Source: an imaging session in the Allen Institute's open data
# Somatostatin cells that take turns: one group for the picture, another for the pause

Somatostatin (Sst) interneurons are often pictured as a single brake on visual cortex, pressed whenever something large and high in contrast appears. In this mouse they divided the work. Of 26 Sst cells that clearly followed a stream of flashed photographs, 17 became active during the pictures. Eight did the reverse. The pictures pushed them down, and they came back in the grey pause that followed.

Both groups cared which picture it was. Some cells answered one photograph out of eight on nearly every showing and ignored the rest, and two strongly favoured the pause after one particular photograph. Sst activity here was less one signal that rises and falls than a handover between small sets of cells, with a different mix for each image and each half of the cycle.

## The circuit and the experiment

Other work shows that Sst cells collect excitation from nearby pyramidal neurons and inhibit their dendrites. They also inhibit, and are inhibited by, interneurons that express vasoactive intestinal peptide (VIP). Tested with gratings, the two classes look like opposites. Sst cells prefer high contrast and are weakly tuned for orientation, while VIP cells prefer low contrast and are often suppressed by strong stimuli. Such suppression is rare in Sst cells (eLife 2020, PMC7591255).

This session followed calcium signals, a slow stand-in for firing, in 33 Sst-labelled cells of a six-month-old male mouse, about 11 times a second. Thirty lay in primary visual cortex (V1): 12 at a nominal depth of 65 µm, 8 at 144 µm and 10 at 292 µm. Three lay 284 µm deep in the neighbouring lateral visual area.

For an hour the mouse saw a photograph for 0.25 s, then grey for 0.5 s, over and over. Now and then the photograph changed to another of the eight, and a lick 0.15 to 0.75 s later earned water. Licking too early postponed the change. On 182 occasions a flash was left out. This was only the mouse's third session with these images, so they were no longer new but still recent. Five minutes of grey screen came before and after the task, and ten showings of a 30-second film ended the session. The mouse ran for 86% of the task, at a median of 33 cm/s, so most of what follows describes a running animal's cortex.

## 1. Two groups alternate with every flash

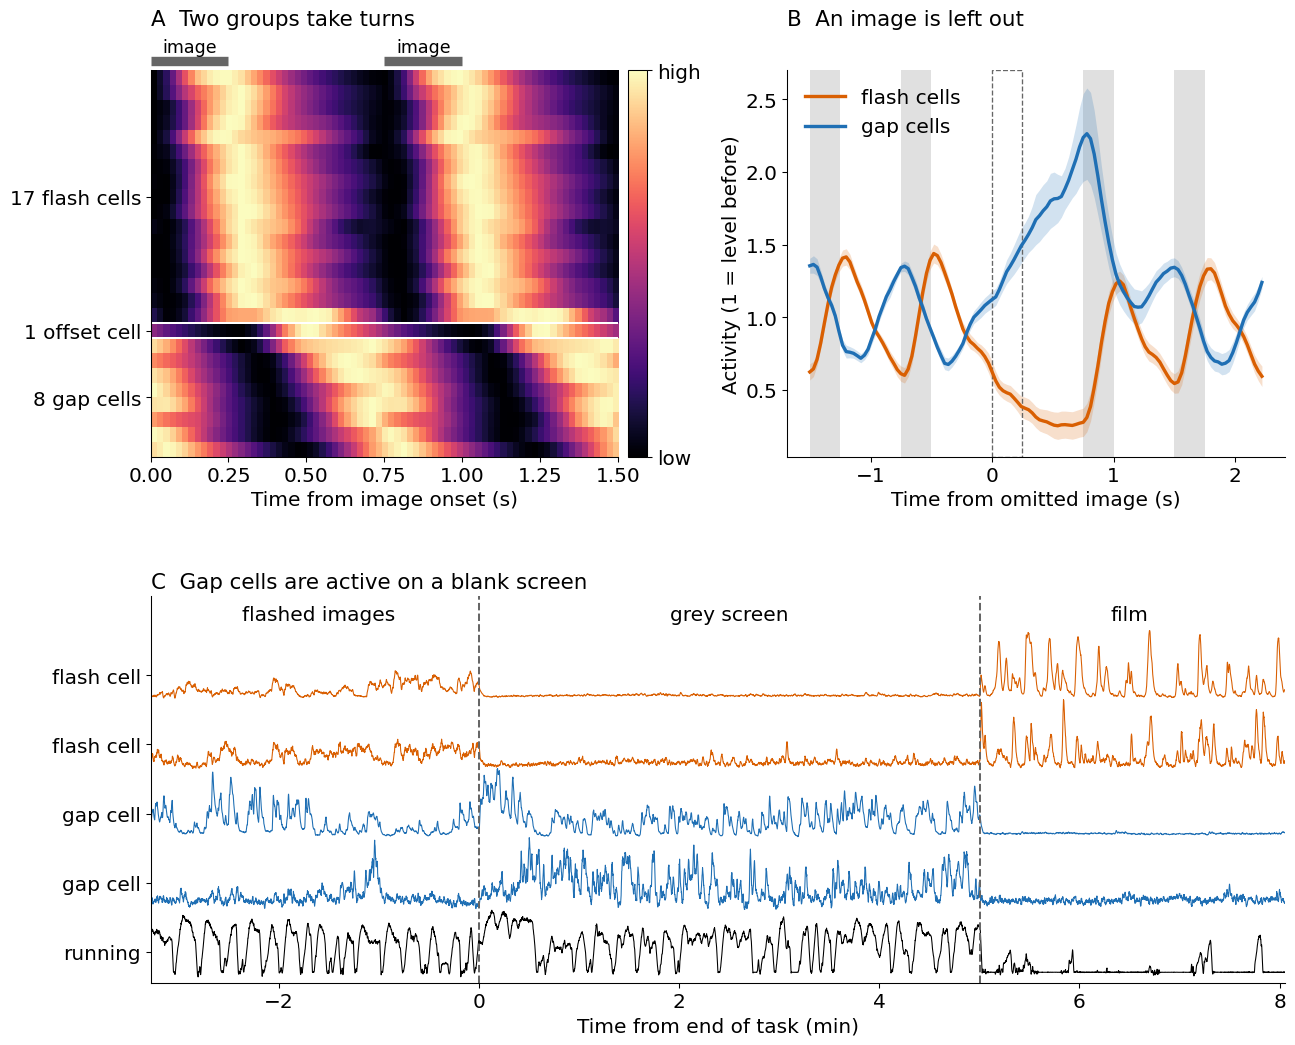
The 17 "flash cells" rose while the image was on and peaked about 0.28 s after it appeared (panel A, each cell with its best image). The eight "gap cells" fell during the image, reached bottom at 0.29 to 0.47 s, and then climbed. They peaked between 0.14 s before and 0.04 s after the next image arrived. One further cell responded just after its image vanished. The remaining seven followed the flashes too faintly to classify.

Gap cells kept their timing in both halves of the hour, and during fast running with no licks. Their rhythm was also present in their raw fluorescence, so it is not a by-product of removing the glow of surrounding tissue.

Seven of the 20 cells in the two upper planes were gap cells, against one of the 13 deeper cells. That hints at a superficial population, but so few cells could split this way by chance (p = 0.11).

The likely drive to flash cells is the ordinary one, from pyramidal neurons excited by the picture. Gap cells must either lose excitation or gain inhibition when a picture appears, and calcium cannot tell which.

## 2. Gap cells are released by a blank screen

When a flash was left out, the flash cells as a group simply faded. Five of the eight gap cells kept climbing, typically to about twice their level at the moment the image was due (panel B). The next real image cut them off. Omitted and normal cycles parted about 0.1 s after the expected onset, roughly when vision first reaches these signals.

A rise at a missing stimulus can look like surprise. The long grey period after the task suggests something simpler. With nothing to expect for five minutes, gap cells stayed busy while most flash cells went nearly quiet (panel C shows two of each). At comparable running speeds, six of the eight gap cells were more active on steady grey than during the task. Fourteen of the 17 flash cells were less active, and the other three barely differed.

By the end of an omission, the five climbing cells had reached 0.8 to 1.5 times their steady-grey level. Most were returning to about where they sit when the screen is empty. The most active one, however, was already near that level when the image was due, and overshot it by about 40%.

The film, which has no pauses, shut the gap cells down apart from brief responses to particular scenes. The mouse largely stopped running then, which could explain some of that silence. But all eight were also near their floor during the 31 seconds of film in which it did run.

This pattern is better known from VIP cells, which are suppressed by familiar images and ramp up during omissions in this task (eLife 2020, PMC7043888). Electrical recordings likewise indicate that omission signals in visual cortex continue a ramp that began when the last image ended (Science Advances 2025, PMC12094227). Here a minority of Sst-labelled cells behaved the same way. Release from image-driven suppression probably explains much of their rise. The overshoot could be a rebound or a sign of expectation.

## 3. Many cells are devoted to one image, and stay so

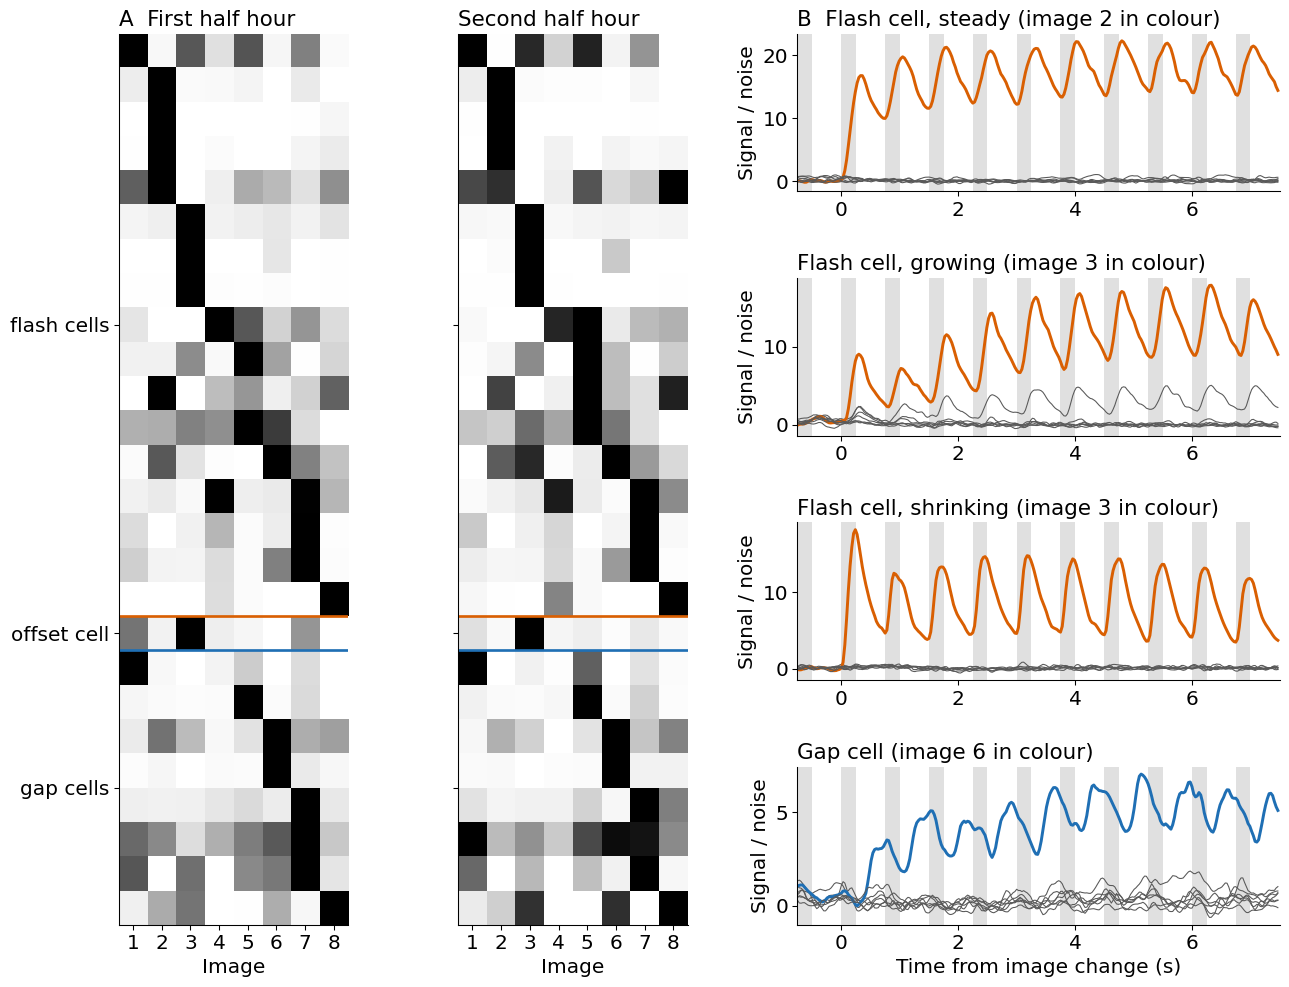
All 26 clearly responsive cells distinguished among the photographs (panel A; each row is a cell, and darker means more active). In the median cell, the second-best image evoked half the response of the best, judged on showings not used to rank them. In nine cells it evoked less than a third. These "one-image cells" were six flash cells, two gap cells and the cell that responded at image offset.

The two most extreme cells, one in superficial V1 and one in the lateral area, responded on at least 99% of repeats of their favourite. Their flash-locked response to any other image was about 1% as large or less. Broad cells existed too: another cell in the same lateral field responded to seven of the eight. Every photograph was the favourite of at least one cell, and the 17 flash cells together identified the image from a single repeated flash 92% of the time, where chance is 12.5%.

Preferences barely moved. A cell's profile across the eight images correlated at a median of 0.97 between the first and second half hours. Twenty-one of the 26 kept the same favourite, where chance would give about three. In the other five the old favourite slipped only to second or third.

Such sharpness is hard to get by averaging all nearby pyramidal neurons. One possibility is that each Sst cell is dominated by a few similarly tuned inputs. Another is that its input is broad, but only the strongest drive crosses a high threshold. The calcium indicator favours bursts and so exaggerates selectivity; the "ignored" images may still evoke a few spikes.

## 4. The pause carries a trace of the picture

The screen is the same grey in every pause, yet gap cells told the pauses apart. Once an image had been repeating, the activity of the eight cells at the end of a pause identified it 57% of the time. Running, pupil size and eye position differed somewhat between images but alone gave no more than 26%. Discounting them left the gap cells at 56%. Much of this accuracy built up over repeats, helped by calcium carried over from earlier cycles. The climb within a single pause gave 31%, still well above chance.

The bottom trace in panel B above shows how this can work. Seven images held that cell well below its steady-grey level. The remaining image also pushed it down while on the screen, but when it vanished the cell rebounded, averaging about twice its steady-grey level. Four of the eight gap cells clearly exceeded their grey level with their favourite image. For the other four, the favourite was essentially the image that suppressed them least.

How long the trace lasts is unknown. During omissions, a full second after the last picture had gone, the gap cells still identified it 39% of the time. But the flash cells, which were mostly just fading by then, managed about 50%, so lingering calcium is enough to produce such a figure.

One possible cause of the selective rebound is an after-effect of the image. Pathways adapted by one pattern would rebound when it is removed, so that uniform grey acts briefly like its negative. Such a trace could help in a task that requires comparing pictures across a blank, but nothing here shows that the mouse used it.

## 5. Repetition wears the response down only a little

Flash cells went on answering a repeated picture. With the mouse running, their response to the sixth to tenth flashes was a median of 1.04 times their response to the first, allowing for calcium left from earlier flashes. Stricter measures gave 0.77 to 0.85. Averaged over all images, a changed image evoked 17% more than the last repeat before a change. Adaptation was therefore mild in the typical cell, and the group gave no large alarm at a change.

Individual cells differed (panel B). Three lost 32 to 41% of their first response and twelve showed no reliable change. Two gained 45 and 65%, though measured simply from trough to peak they only held steady. The growing and the shrinking cell in the figure preferred the same photograph and were recorded at the same moments, the first in V1 and the second in the lateral area. The growing cell's dip at the second flash reflects the mouse braking. But the two cells still diverged when it ran straight through the change, so neither the picture nor braking explains their difference.

In other work, Sst cells in layer 4 become more active as a grating grows familiar over days, an effect that emerges within seconds of each viewing (Journal of Neuroscience 2021, PMC8287992). With these recently learned images, there was no such common build-up. A reasonable guess is that each cell strikes its own balance between inputs that tire and inputs that strengthen with repetition.

## 6. Quiet cells were waiting for a different scene

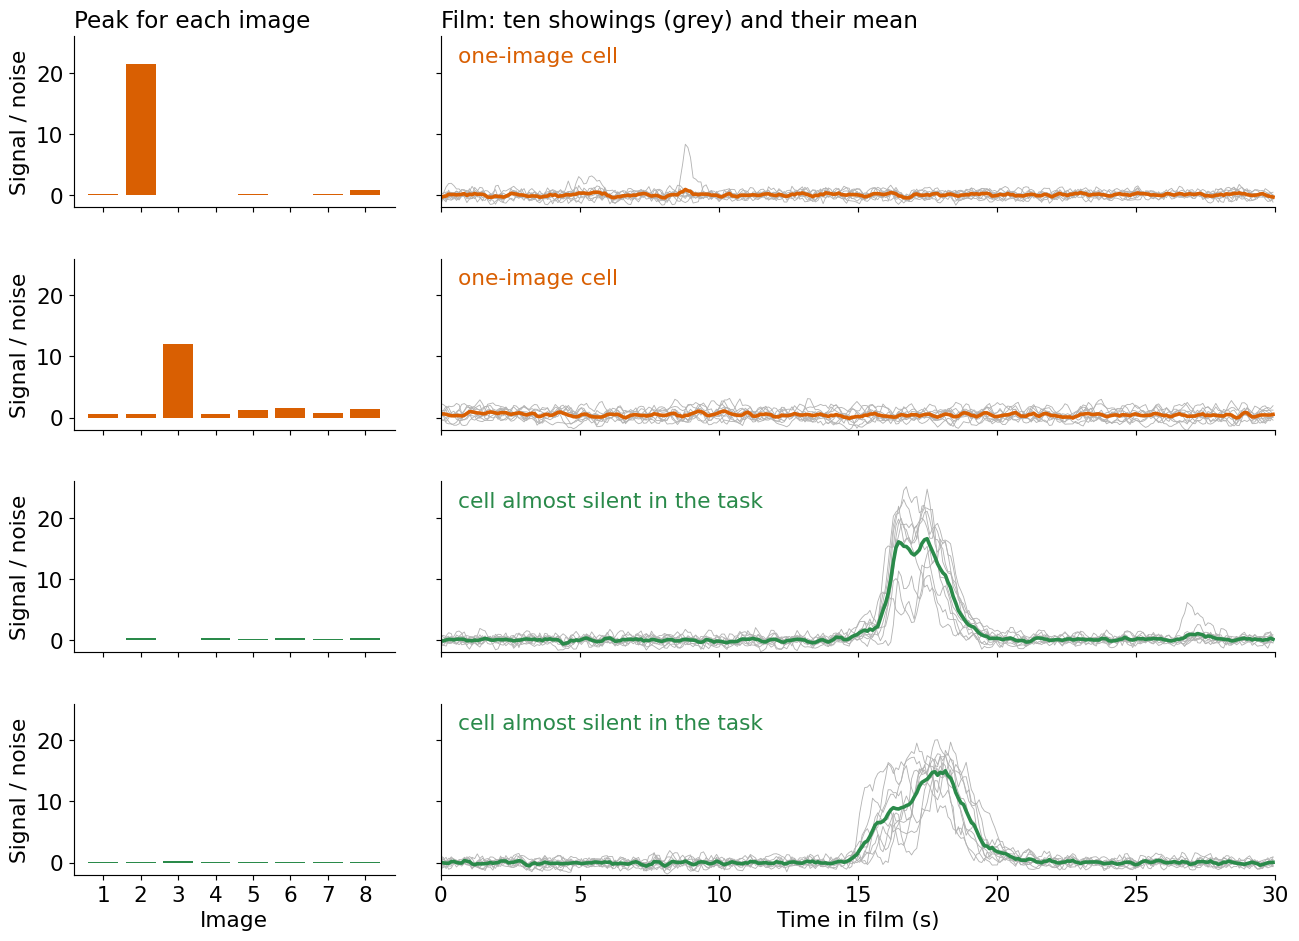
The film showed that silence in the task did not mean a weak cell. Eighteen of the 33 cells repeated their film response reliably, with a correlation above 0.3 between showings. They included four of the seven cells that had barely followed the photographs.

Two superficial V1 cells had spent the hour with average responses under half the size of their recording noise. In the film, both rose to 15 to 17 times that noise during the same stretch of two to three seconds, and responded there on all ten showings. Conversely, five of the nine one-image cells found nothing in the film to respond to repeatably.

In all, 30 of the 33 cells responded clearly to something. Eight photographs sample little of the visual world, and the cells they missed probably need another pattern, or motion. The mouse's stillness during the film may also have changed which cells could be recruited.

## 7. Most cells share little beyond stimulus and running, but one pair stands out

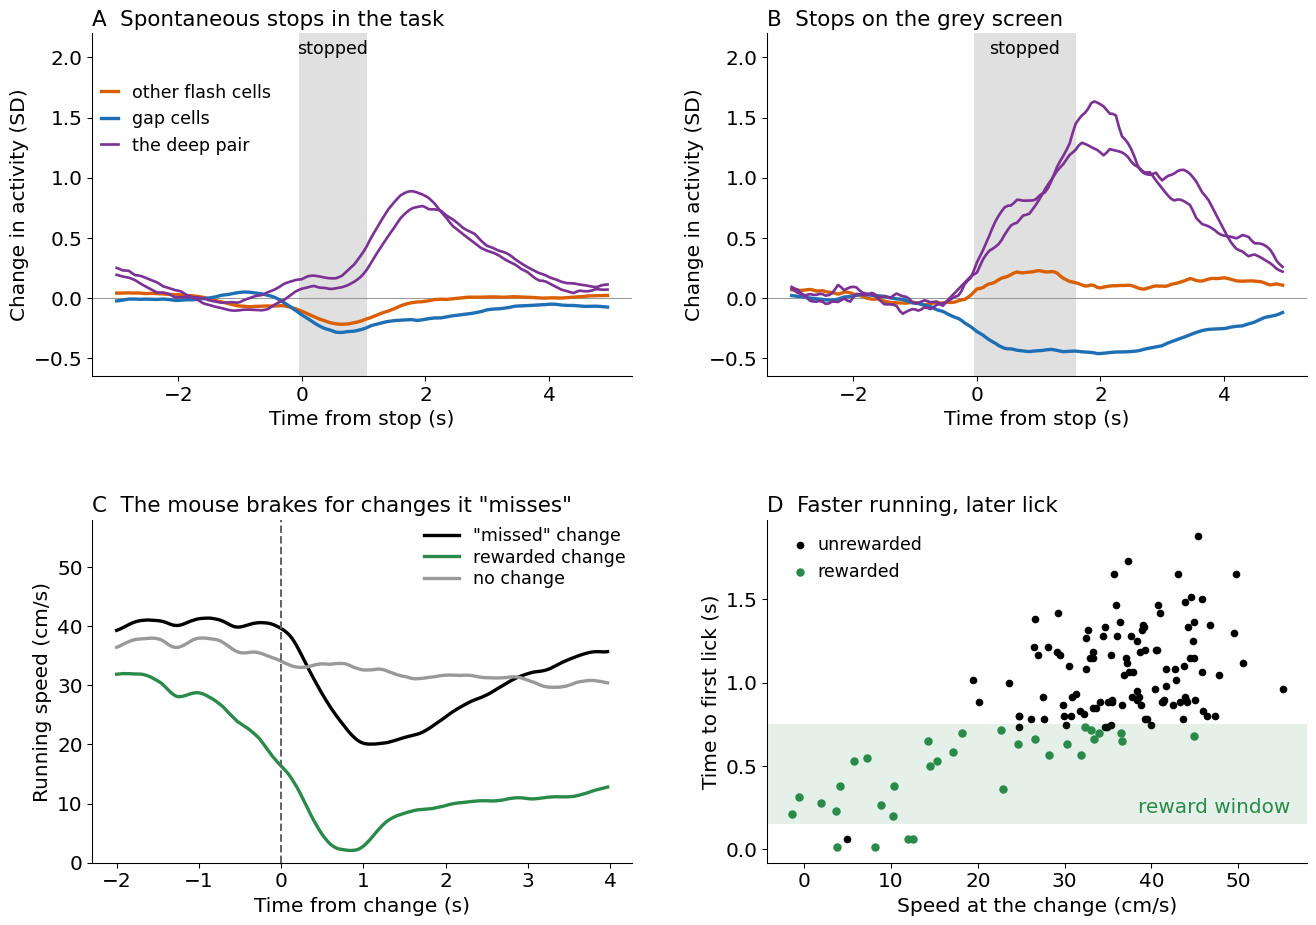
Running strengthened the rhythm of both groups by a median of 1.3 to 1.4 times at high speed compared with near standstill, less consistently in gap cells. Across 163 spontaneous stops in the task, 16 of the 26 cells dipped and four rose (panel A). The mouse licked at nearly all of these stops and its brain shifted slightly, so the dips need not reflect speed alone. On the grey screen, most gap cells still dipped at stops, but flash cells, with little activity to lose, did not as a group (panel B). For flash cells this fits earlier findings that running boosts Sst cells during visual stimulation but has little effect in darkness (eLife 2016, PMC5030095).

Once image, movement, pupil and shifts of focus were accounted for, most cells fluctuated almost independently from flash to flash. Their mean pairwise correlation was 0.02 to 0.03: about 0.04 within each group and near zero between the groups. Fewer than 5% of the 325 pairs exceeded 0.2. Noise in these dim cells lowers all such values, as does their silence during most images. While a shared favourite was showing, pairs of flash cells correlated at about 0.13, and a flash cell and a gap cell at about −0.05. Whether flash cells directly silence gap cells cannot be settled from links this weak.

Three broadly tuned flash cells, two in V1 and one in the lateral area, correlated at about 0.3. The tightest link joined two other flash cells at 292 µm in V1. Their image preferences were unrelated, yet their fluctuations correlated at 0.43, equally in both halves of the session. Both surged about 1.8 s after the mouse stopped, as it was setting off again. They did so on the blank screen too, although at the 13 stops there without a lick the surge averaged less than half as large. The brain's own movement peaked earlier, around the stop itself, and the surrounding tissue showed almost none of the surge.

This pair seems to share an input that needs no picture and is tied to the sequence of stopping, licking and restarting. Molecular subtypes of Sst cell are known to differ in how they follow behavioural state (Nature 2022, PMC9279161). That these two belong to one such subtype is a guess.

## 8. The mouse saw far more changes than it was paid for

By the task's scoring the mouse did badly, catching 33 of 270 changes (12%). Its legs showed otherwise (panels C and D). It almost never licked at speed: 96% of licking bouts began below 10 cm/s. To respond, it first had to brake.

When a change came during running, braking was evident within about 0.2 s. The mouse halved its speed within about a second after 58% of such changes, against 12% of comparable unchanged flashes. The lick then tended to arrive too late. In 97 of the 237 "misses" (41%), the first lick fell between 0.75 and 1.5 s, compared with 9% after unchanged flashes. The faster the mouse was going, the later it licked (rank correlation 0.56 overall, and 0.33 for changes met above 20 cm/s).

Many rewards, in turn, may have been luck. Nineteen of the 33 came when the mouse was already slow, and at those speeds it licked after unchanged flashes nearly as often as after changes (54% against 61%). Braking for changes waned from 83% in the first third of the hour to 40% in the last. By then the mouse was running faster and also braked less for unchanged flashes (7%, down from 25%).

The Sst cells did not share that decline. Flash cells identified the new image on 78% of changes in the first third and 85% in the last. They did so on 85% of changes that drew no lick within 1.5 s, 80% of those with an unrewarded lick and 70% of rewarded ones, a difference within chance. Their responses were somewhat smaller on rewarded trials, but not reliably so once speed and time in the session were allowed for. The picture was represented in visual cortex whether or not the mouse acted. The failures probably arose later, in motivation and in the time it takes to stop.

## What this one session can support

These are 33 cells in one mouse on one day, so the proportions are rough, and nothing here shows whether learning created the two groups. Cell identity rests on a genetic label that also marks some fast-spiking interneurons, by one count at least 3% of labelled cells in upper V1 and 6 to 10% elsewhere in cortex (Frontiers in Neural Circuits 2013, PMC3857604). That is probably too few to explain eight gap cells, but their identity was not checked. Focus in the two upper planes also shifted during the session, changing some cells' signals severalfold, so the stability found here concerns preference and timing, not strength.

Within those limits, Sst activity did not switch off between pictures. It passed to other cells, and which ones depended on what had just been seen. If the two groups contact different targets, the cortex would face one pattern of inhibition while viewing an image and another while waiting for the next. Whether they do is the main question this recording leaves open.

